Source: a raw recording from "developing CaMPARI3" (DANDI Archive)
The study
CaMPARI is a fluorescent calcium sensor that violet light converts permanently from green to red while calcium is high. It also dims reversibly when it binds calcium. To develop CaMPARI3, the authors expressed CaMPARI1 and candidate variants in mice with viral vectors and compared them by two-photon imaging of living visual cortex.

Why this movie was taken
It is one of many recordings in that comparison. Mouse AAV CaMPARI 1 C13 (P60, sex not recorded) has CaMPARI1 from a local AAV injection. Primary visual cortex, 145 µm deep by the recording's name, 950 nm excitation. Whether stimuli were shown is not stated, and no violet-light timing is given. Left: fluorescence; active neurons should get darker. Right: same area, fall below each pixel's 85th percentile in this clip, in noise units (1 black, 21 white), so a calcium rise appears white. The clip covers 0 to 39.73 s in 150 frames, about 0.27 s apart, each averaging 8 raw frames (30 Hz), with smoothing of 0.40 s in time, and 1 (left) or 3 (right) raw pixels. It was chosen to include the clearest local dip in the authors' traces, so is not a random sample. Motion and bleaching are uncorrected; these, stray light, vessel shadows and noise mottle can also show. Spatial scale not recorded; the view may be rotated or mirrored.

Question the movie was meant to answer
Does CaMPARI1 fluorescence change over time in this field, and if so where, when and for how long?

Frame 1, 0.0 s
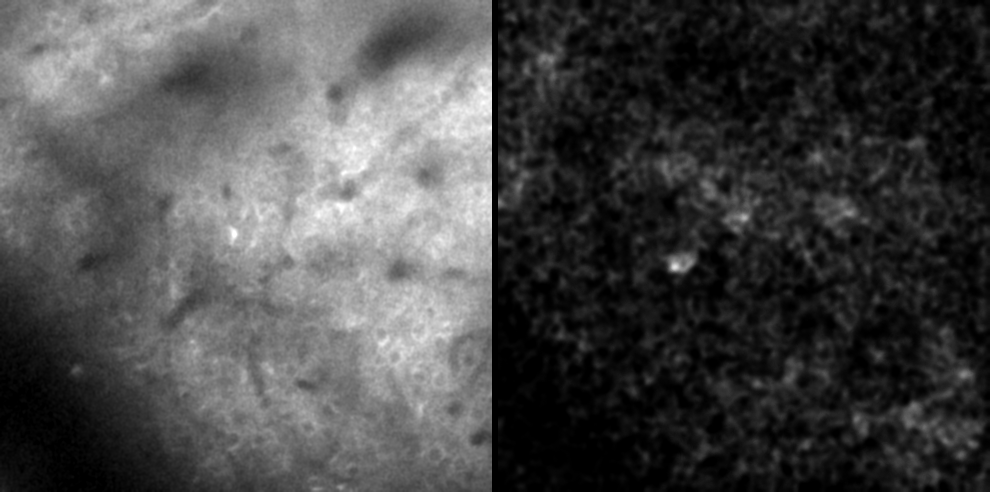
Layer 2/3 neurons of mouse primary visual cortex are probably the cells here, judging from the 145 µm depth. Many appear as small rings, clearest in the lower half of the field, because CaMPARI1 fills the cytoplasm and is largely kept out of the nucleus. Between them, the sensor in dendrites and axons gives the diffuse glow of neuropil, and blood vessels, which lack sensor, cut dark gaps and shadows through it.

When a cortical neuron spikes, voltage-gated channels admit calcium; calmodulin in CaMPARI1 binds it and the green form dims, recovering as pumps and exchangers clear the calcium. The movie tests this reversible dimming, not the permanent violet-driven conversion.

The tissue is not at rest when the clip opens: the field as a whole already sits about 4% below its baseline, and one compact site beside a short vessel segment, about one or two cell bodies wide, is dimmed much further, by about 16%. That fits calcium rises already under way, probably large in one soma and its nearby processes and weaker but shared across the neuropil. Slightly stronger patches nearby and among the ringed cells of the lower field could be part of the shared activity. A small tissue shift, blood-flow change or change in overall brightness could also darken the tissue, so the time course matters.

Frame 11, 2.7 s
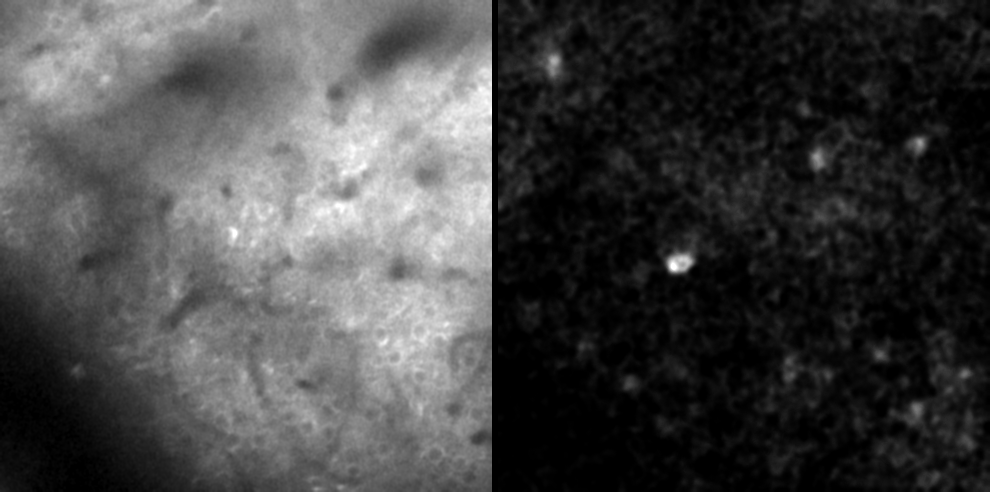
One neuron's calcium stays high and probably climbs further: the compact site near the short vessel segment deepens from about 16% to 20% below baseline over these 2.7 s with no clear sign of recovery. Its dip now resembles a small ring with a weaker centre, as expected for CaMPARI1 dimming in cytoplasm around a nucleus, which strengthens the case for a soma. Continued spiking probably keeps calcium entering faster than it is cleared, though slow calcium release from the sensor, a known limit of CaMPARI1 (PMC6202339), could also prolong the dip.

Other probable cells are active too. Two soma-sized sites in the bright upper tissue are already faintly dimmed at 0 s and stand out clearly by 1.9 s as they deepen and the background begins to clear; another, beyond the broad vessel shadow, sharpens by 2.7 s. Meanwhile the diffuse neuropil dip starts to ease, and the patch among the lower ringed cells weakens late. Such local changes while the surroundings recover, without an obvious tissue shift, favour separate cellular calcium rises over motion, but small local movement remains possible.

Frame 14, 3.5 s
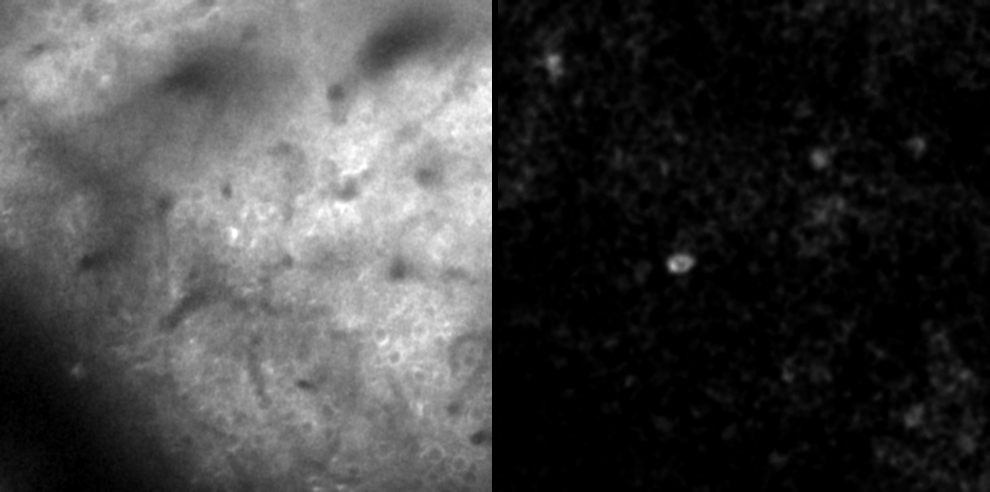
The most active neuron has begun to recover. Its dip is deepest, about 20% below baseline, at 2.4 to 2.7 s and is roughly a quarter weaker by 3.5 s, so calcium clearance, or calcium unbinding from the sensor, now outpaces entry. The dip still dominates the field, so calcium probably remains well above rest. As it weakens, the ring with a faint centre stands out more clearly, matching CaMPARI1 in cytoplasm around a nucleus and further supporting a single soma over a blood-flow shadow.

The other probable cells decline too, but unequally: the upper-tissue pair fades, one member more than the other, while a small site among the lower ringed cells has almost vanished by 3.5 s. The diffuse neuropil dip also subsides across most of the field, by about half since the clip began, leaving a weak patch below the pair. This could be shared synaptic activity ending, but such widespread recovery could also reflect a small drift in brightness or focus, which would exaggerate the cells' apparent recovery.

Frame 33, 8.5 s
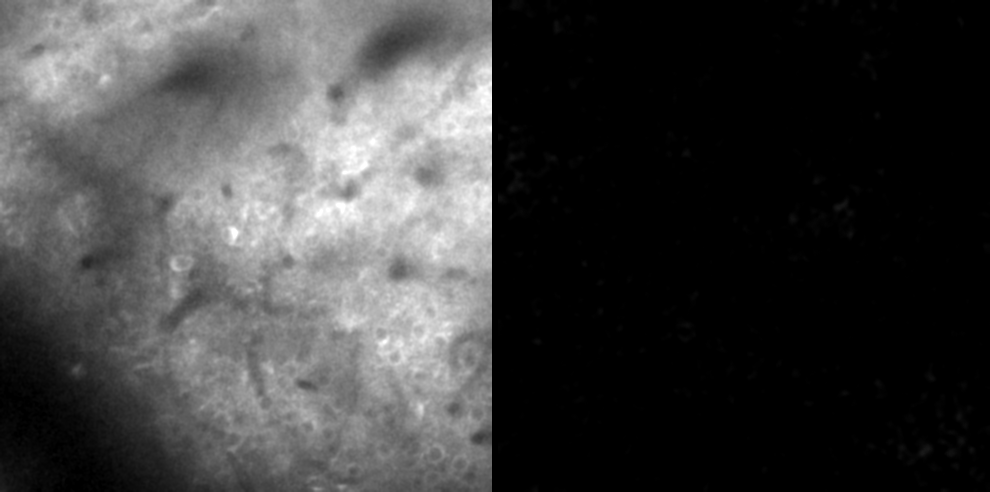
The most active neuron clears its calcium load: its dip falls steeply between 3.5 and 4.3 s, is about three-quarters gone by 5.1 s and fades fully only by about 7 s. As it fades, a CaMPARI1-filled ring emerges at the same spot beside the vessel and is distinct by 7.7 s, so a dimmed soma has regained its fluorescence around a dark nucleus. This is strong evidence for reversible calcium-dependent dimming in one cell. Spiking has probably slowed or stopped, letting pumps and exchangers win, although slow calcium release from CaMPARI1 probably stretches the late tail.

The upper-tissue pair also recovers, mostly by 4.3 s. A bright ringed neuron at the edge of the lower cluster then responds separately: it starts to dim at about 5.3 s, falls to about 10% below its surroundings at 6.4 s as its bright crescent of cytoplasm almost disappears, and is nearly back by 8 s, suggesting a brief, weaker burst. It rises while the shared dip is fading, so it is not simply part of it. Diffuse neuropil dips linger to 5.9 s, nearly vanish by 7.7 s and return only faintly at 8.5 s, perhaps from a lull in shared synaptic activity, though brightness or focus drift could contribute.

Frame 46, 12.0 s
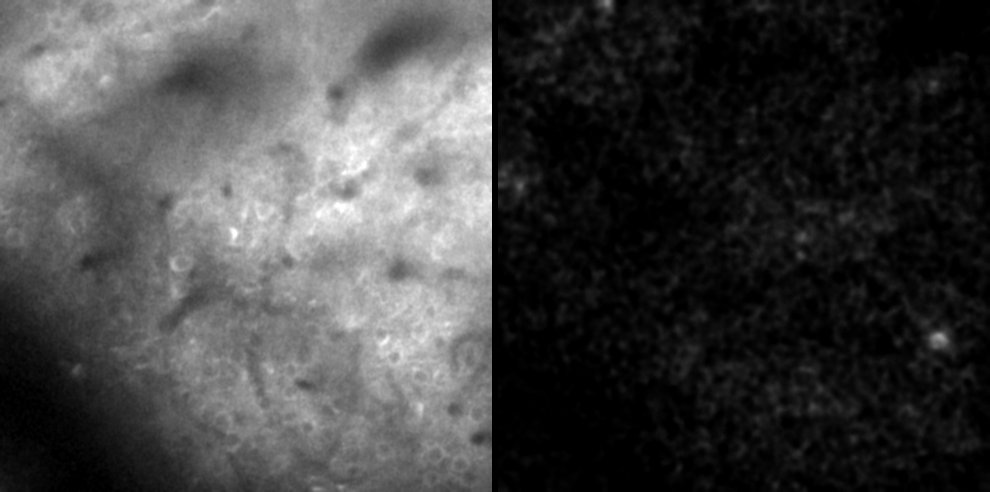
The local network passes through a quiet spell and then becomes active again, with one neuron leading. From 8.5 to 10.1 s the remaining weak dips fade until almost all the tissue sits near its low-calcium level. The neuron that dominated earlier stays bright through this spell; its ring starts to fade from about 11.3 s, though it is still brighter than or close to its baseline until nearly the end, so no dip stands out there yet.

A small site in the mid-field neuropil dims faintly by 10.9 s. A soma-sized site beside the cluster of ringed cells then appears at 11.5 s and is the strongest dip by 12.0 s. A second compact site, cut off by the edge of the field in the far upper tissue, rises with it. These fast onsets suggest new bursts of spiking, with calcium entering faster than it is cleared; both responses are still rising.

A diffuse dip begins slightly earlier, at about 10.8 s, and by 12.0 s has lowered the whole field by about 4%, by similar fractions in bright tissue and in most vessel shadows, where much of the light is probably scattered from elsewhere. Shared synaptic input could raise calcium in many dendrites and axons together, but a small brightness shift would look much the same, and some cell rings look slightly softer. The compact sites stand well above this background, so their calcium rises are the safer reading.

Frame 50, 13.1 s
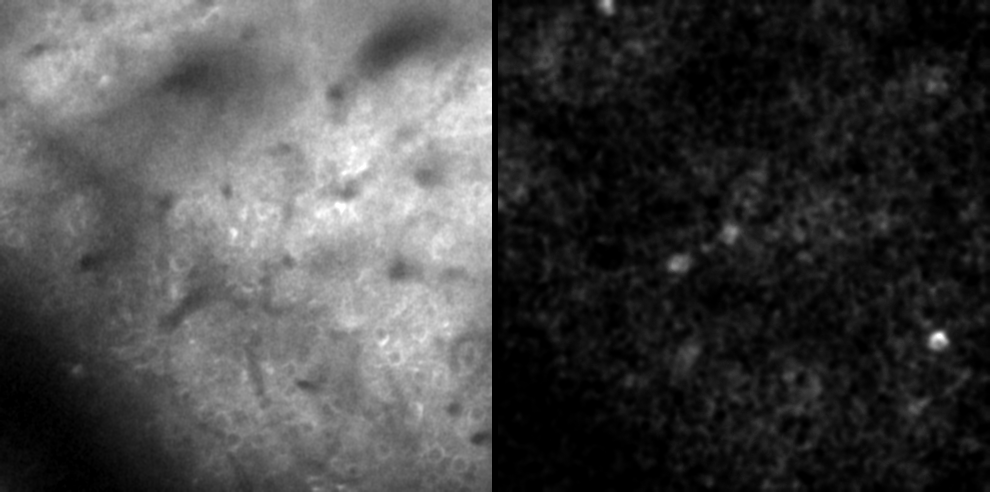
The earlier dominant neuron becomes active again, about seven seconds after its first dip cleared in most part. Its bright CaMPARI1 ring beside the vessel has been fading since about 11.3 s, half a second after the diffuse dip began; a soma-sized dip below baseline appears by 12.5 s and deepens through 13.1 s. Repeating at the same cell suggests renewed spiking and confirms that its sensor was reset rather than lost.

The compact bright cell or process nearby dims alongside it but slightly later, reaching half its depth about 0.7 s after the dominant neuron, perhaps through shared input of different strength. The soma beside the ringed cluster still leads: its dip strengthens quickly until about 12.8 s and more slowly after that, so calcium entry and clearance may be approaching balance. The compact site at the far upper edge of the field stays strongly dimmed.

Weaker dips also grow in an elongated patch of the lower tissue, along a thin process-like line and across the neuropil. This could be recruitment of dendrites and axons, but slight defocus would also dim bright rings and spots, so the neuropil part is less certain than the somata.

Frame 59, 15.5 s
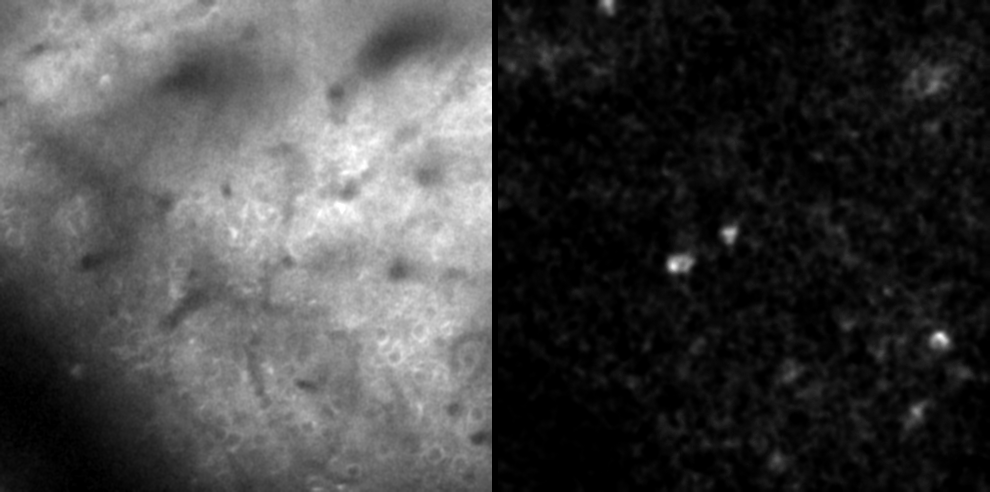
The local response becomes more selective: several compact sites hold high calcium while the diffuse neuropil dip, deepest near 13.6 s, eases by about a quarter and then levels off. The earlier dominant neuron and the bright cell or process beside it strengthen together until about 14.7 to 14.9 s. Slight defocus, raised earlier, would not easily deepen these two dips while the background recovers, so paired calcium rises are now more likely. A faint bridge between them, clearest around 14 s, could be a dendrite, but their connection is unproven.

Recovery then diverges. The soma beside the ringed cluster peaks first, near 14.1 s, and declines together with the compact site at the far upper edge of the field. The smaller partner also weakens by 15.5 s, while the dominant neuron stays strongly dimmed, probably because its calcium entry lasts longer or its clearance is slower.

Weaker sites join: a small ring among the lower cells appears by 14.4 s and fades, a branched patch nearby persists, and a patch beyond the broad vessel shadow grows, perhaps local neuropil or an out-of-focus cell.

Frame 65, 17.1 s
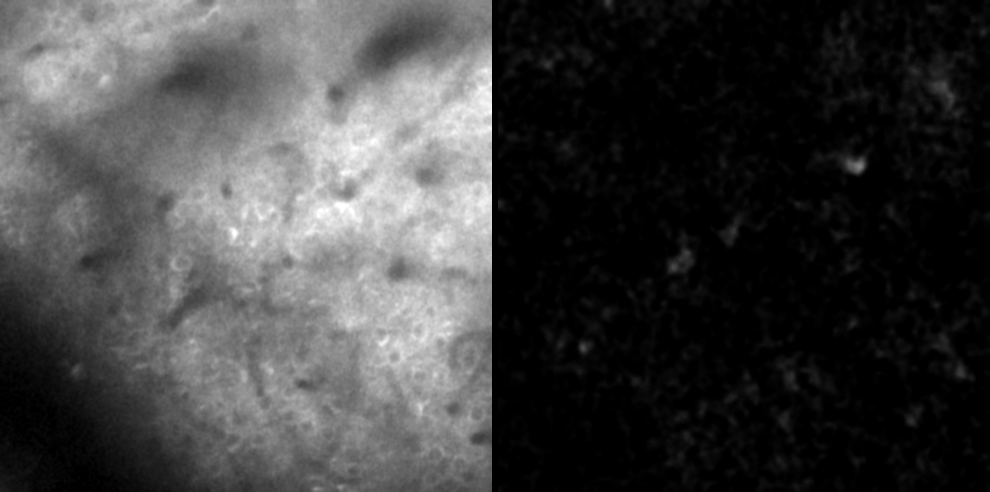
The cells that led this episode are now clearing their calcium at different rates. The soma beside the ringed cluster recovers fastest, its dip thinning to a partial ring by 16.0 s and nearly merging into the background by 16.5 s; the compact site at the far upper edge of the field fades with it. The dominant neuron and its smaller partner fade more gradually. By 17.1 s the dominant neuron has regained over half its lost fluorescence and its CaMPARI1 ring is distinct again beside the vessel, so this second load, about 4.4 s long at half depth, is also reversible, probably because spiking has slowed and pumps are catching up.

Another compact site, in the bright upper tissue near a small vessel, emerges at 16.0 s and strengthens until about 16.8 s. A faint extension, clearest at 16.3 to 16.5 s, could be a dendrite. Its rise while the others fall favours a local calcium increase, although movement of the vessel edge is possible.

Diffuse dips fade almost everywhere by 17.1 s, suggesting quieter neuropil, but the tissue also looks brighter and crisper, so focus or brightness drift may exaggerate the recovery.

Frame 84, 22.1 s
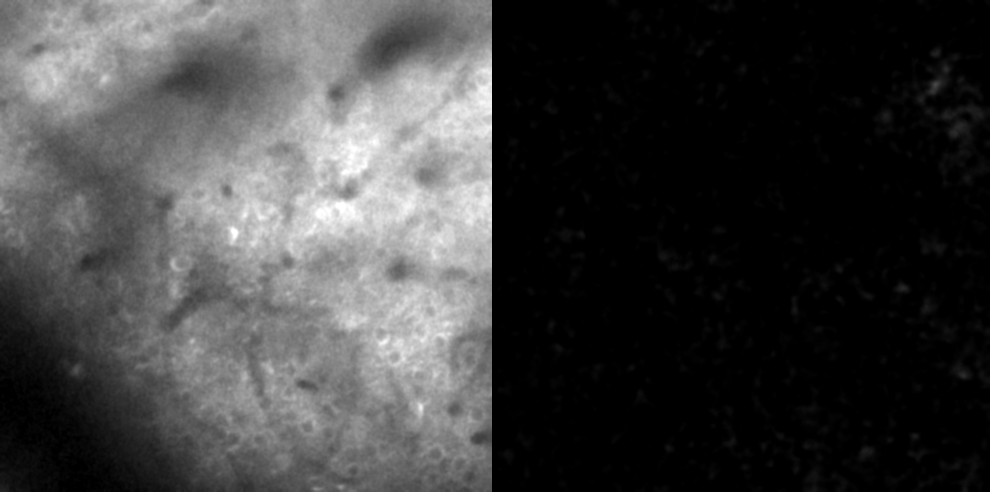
The local network enters its quietest spell since about 10 s, as the last calcium loads clear. The upper-tissue site beside the small vessel falls steeply by 17.9 s and is gone by 18.7 s, so its rise was brief and reversible. The dominant neuron also reaches baseline by 17.9 s, and nearly all cells and neuropil sit at low calcium by 18.7 s. Because this calm is so widespread, a small brightness or focus drift may deepen it.

The dominant neuron then shows a faint dip at 20.5 s, still weakly present at 21.3 s and almost lost by 22.1 s. This could be a few spikes, but it is too weak to count as a third full response.

A diffuse patch in the upper tissue beyond the broad vessel shadow nearly clears by 18.7 s, then slowly strengthens and spreads through 22.1 s. Its mottled form lacks a cell outline, so local neuropil activity is possible, but slow tissue drift would look similar.

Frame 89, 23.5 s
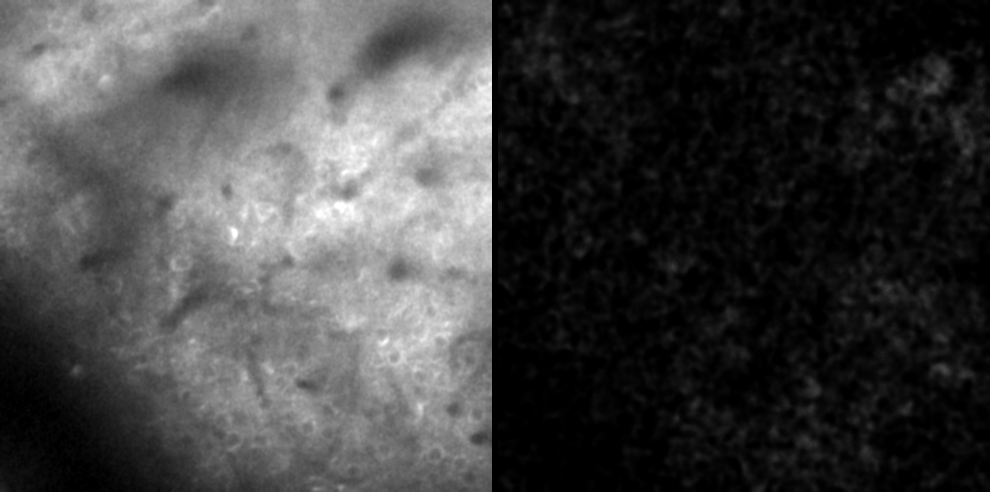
The quiet spell ends with a shared, diffuse dip. Most tissue stays near its low-calcium level through 22.7 s; weak dips then appear at 22.9 s and grow quickly to 23.5 s across the neuropil, including the lower ringed cells and the bright upper tissue on both sides of the vessel shadows. Synchronous synaptic input could raise calcium in many dendrites and axons at once, each dimming CaMPARI1 slightly. The previous shared dip began at about 10.8 s, so this one follows after about 12 s and has a similar speed, which favours a repeated drive over random drift. As before, the field dims first. No cell dominates yet, though the earlier dominant neuron's site is already faintly raised and its ring slightly dimmer than at 22.7 s. A small recurring brightness or focus shift remains possible, because a field-wide dimming would also score highest where sensor signal is strong.

The patch beyond the broad vessel shadow is the exception: already dimmed before this onset, it persists and strengthens modestly. Its separate timing leaves local neuropil activity possible, though slow tissue drift still fits.

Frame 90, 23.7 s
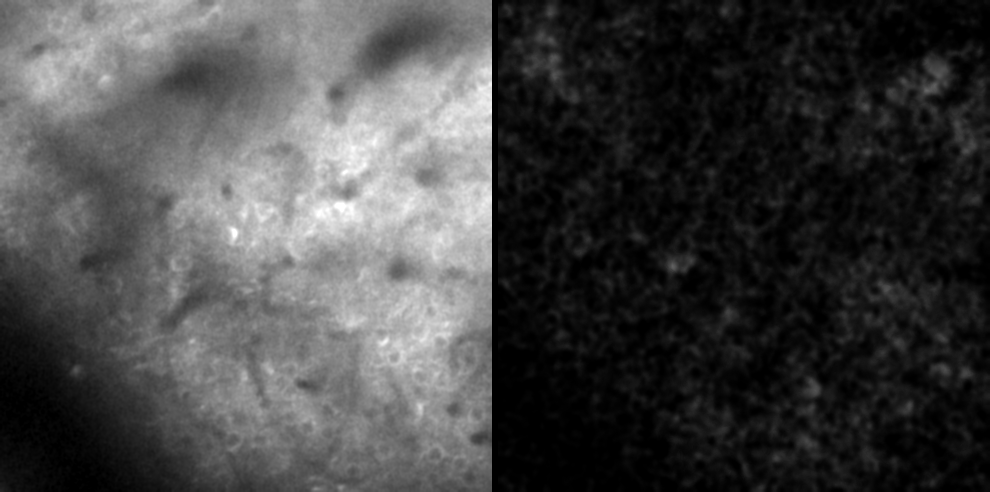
The earlier dominant neuron probably begins another calcium rise, now standing slightly above the shared dip. At 23.5 s its site beside the vessel was only faintly raised; by 23.7 s it is a compact, soma-sized dip, and its CaMPARI1 ring looks fainter. Dimming in the same place as its two earlier full responses, about half a second after the diffuse dip began, suggests renewed spiking, with calcium starting to enter faster than it is cleared. The signal is still weak and rests on few frames, so it could yet fade like the small dip at 20.5 s.

The diffuse dip also deepens among the lower ringed cells and in bright tissue on both sides of the vessel shadows, and the patch beyond the broad shadow persists. Shared synaptic input could drive both neuropil and neuron; a brightness or focus shift could still produce the broad part but not a dip this local.

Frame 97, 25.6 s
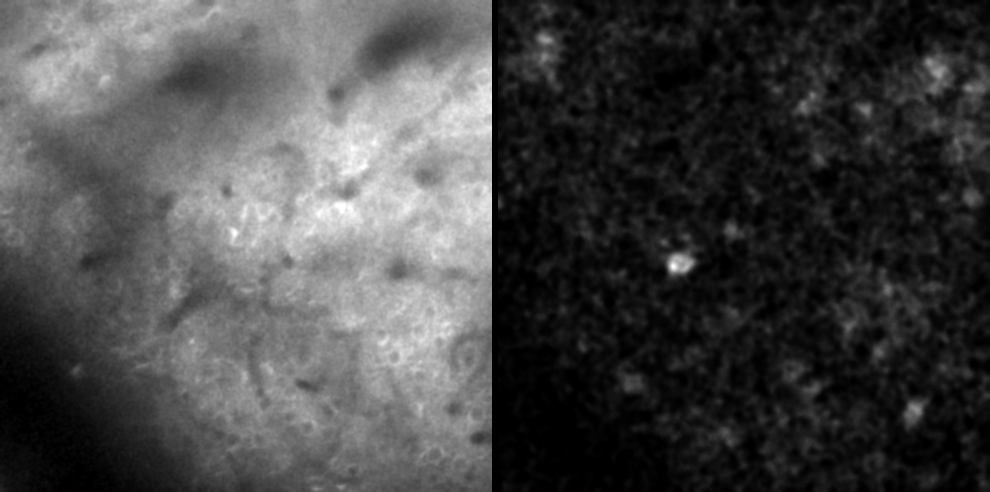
The earlier dominant neuron does enter a third full calcium rise, settling the last note's doubt. Its soma-sized dip strengthens sharply between 24.0 and 24.3 s, keeps growing to about 25.1 s and then nearly levels off, while its CaMPARI1 ring beside the vessel fades. Renewed spiking probably let calcium enter faster than it was cleared, with the two now nearer balance.

A compact bright site among the lower ringed cells emerges at about 24.3 s and is clear by 25.3 s. The bright partner of the dominant neuron dims only weakly and reaches half its depth at about 25.2 s, more than a second after the dominant cell. It also lagged in the previous episode, by about 0.7 s, so the order is the same but the partner's recruitment is later and weaker this time.

In the upper tissue, the patch beyond the broad vessel shadow grows more compact, and several small sites appear around 25.1 s. These could be somata or dendrites recruited by shared input. Slight softening of the bright structures means defocus may add to the weaker dips, but would not easily explain the dominant cell's.

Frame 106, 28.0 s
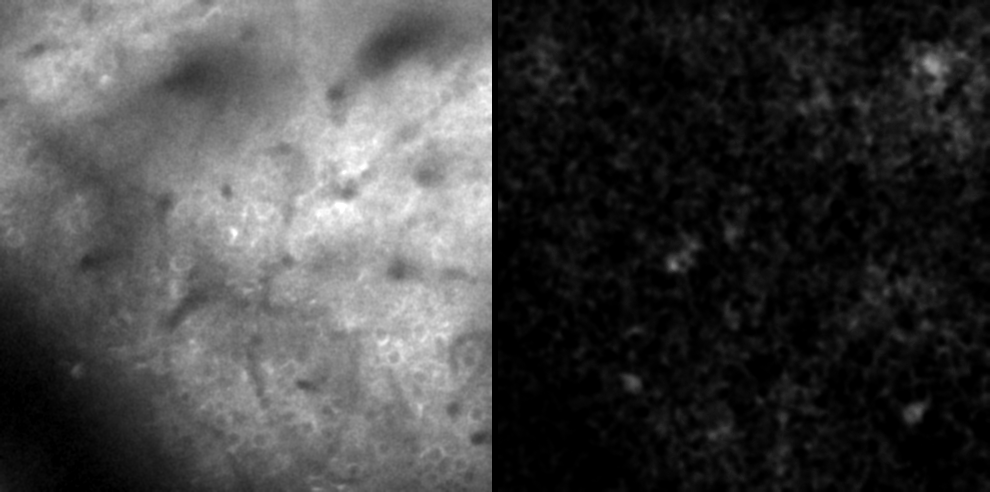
The dominant neuron is now clearing its third calcium load. Its dip holds near its plateau until about 26.7 s, then falls steeply to a weak, broken ring by 28.0 s. The faint centre, clear at 27.2 s, again fits CaMPARI1 in cytoplasm around a nucleus. Spiking has probably slowed, letting pumps and exchangers catch up; at about four seconds between half-depth points, this load is close in length to the second.

Its bright partner stays weak, peaking around 26.1 to 26.4 s before fading. The compact site among the lower ringed cells recovers later: it is strongest near 26.4 to 26.7 s, with a short spur that could be a dendrite, and is only partly faded by 28.0 s. A small site beside the dark tissue edge strengthens by 26.4 s and still lingers.

Diffuse neuropil dips start to subside after about 26.4 s, perhaps helped by slight refocusing. The patch beyond the broad vessel shadow does the opposite, reaching its strongest at about 27.7 s, so its source, or local drift, is separate.

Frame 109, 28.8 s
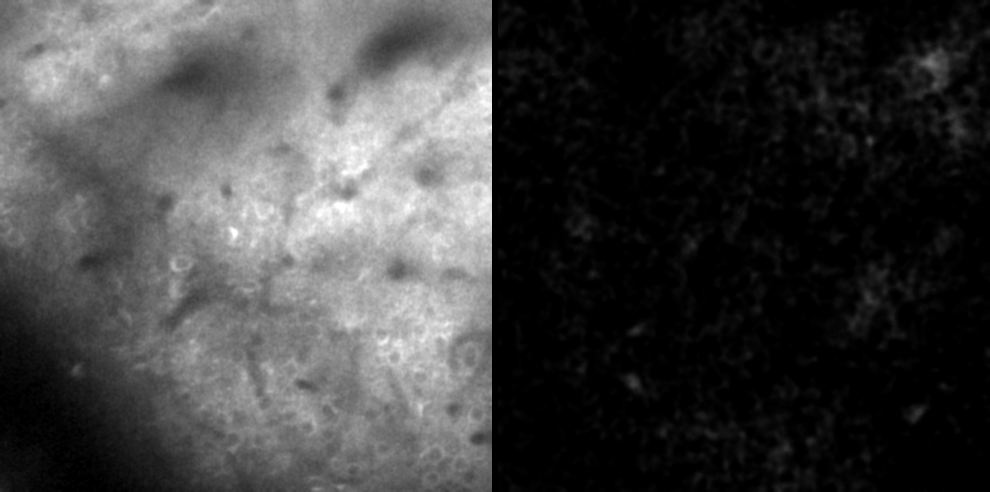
The dominant neuron finishes clearing its third calcium load. The remnant of its dip is faint by 28.3 s and gone by about 29 s, while its CaMPARI1 ring beside the vessel becomes crisp again by 28.8 s. At half depth this load lasted about 4.1 s, close to the second's 4.4 s, so the same soma has now dimmed and recovered three times.

The compact site among the lower ringed cells and the one beside the dark tissue edge decline more slowly and still linger at 28.8 s. Their calcium entry may have ended later, or their clearance may be slower.

Neuropil dips fade across most of the field, consistent with a lull in shared synaptic input, though the tissue also looks slightly crisper, so refocusing may contribute. Two diffuse patches outlast this: one beyond the broad vessel shadow, now weaker and less compact, and a faint one in the tissue above the lower ringed cells. Neither has a clear cell outline, so local neuropil activity or slow drift remains possible.

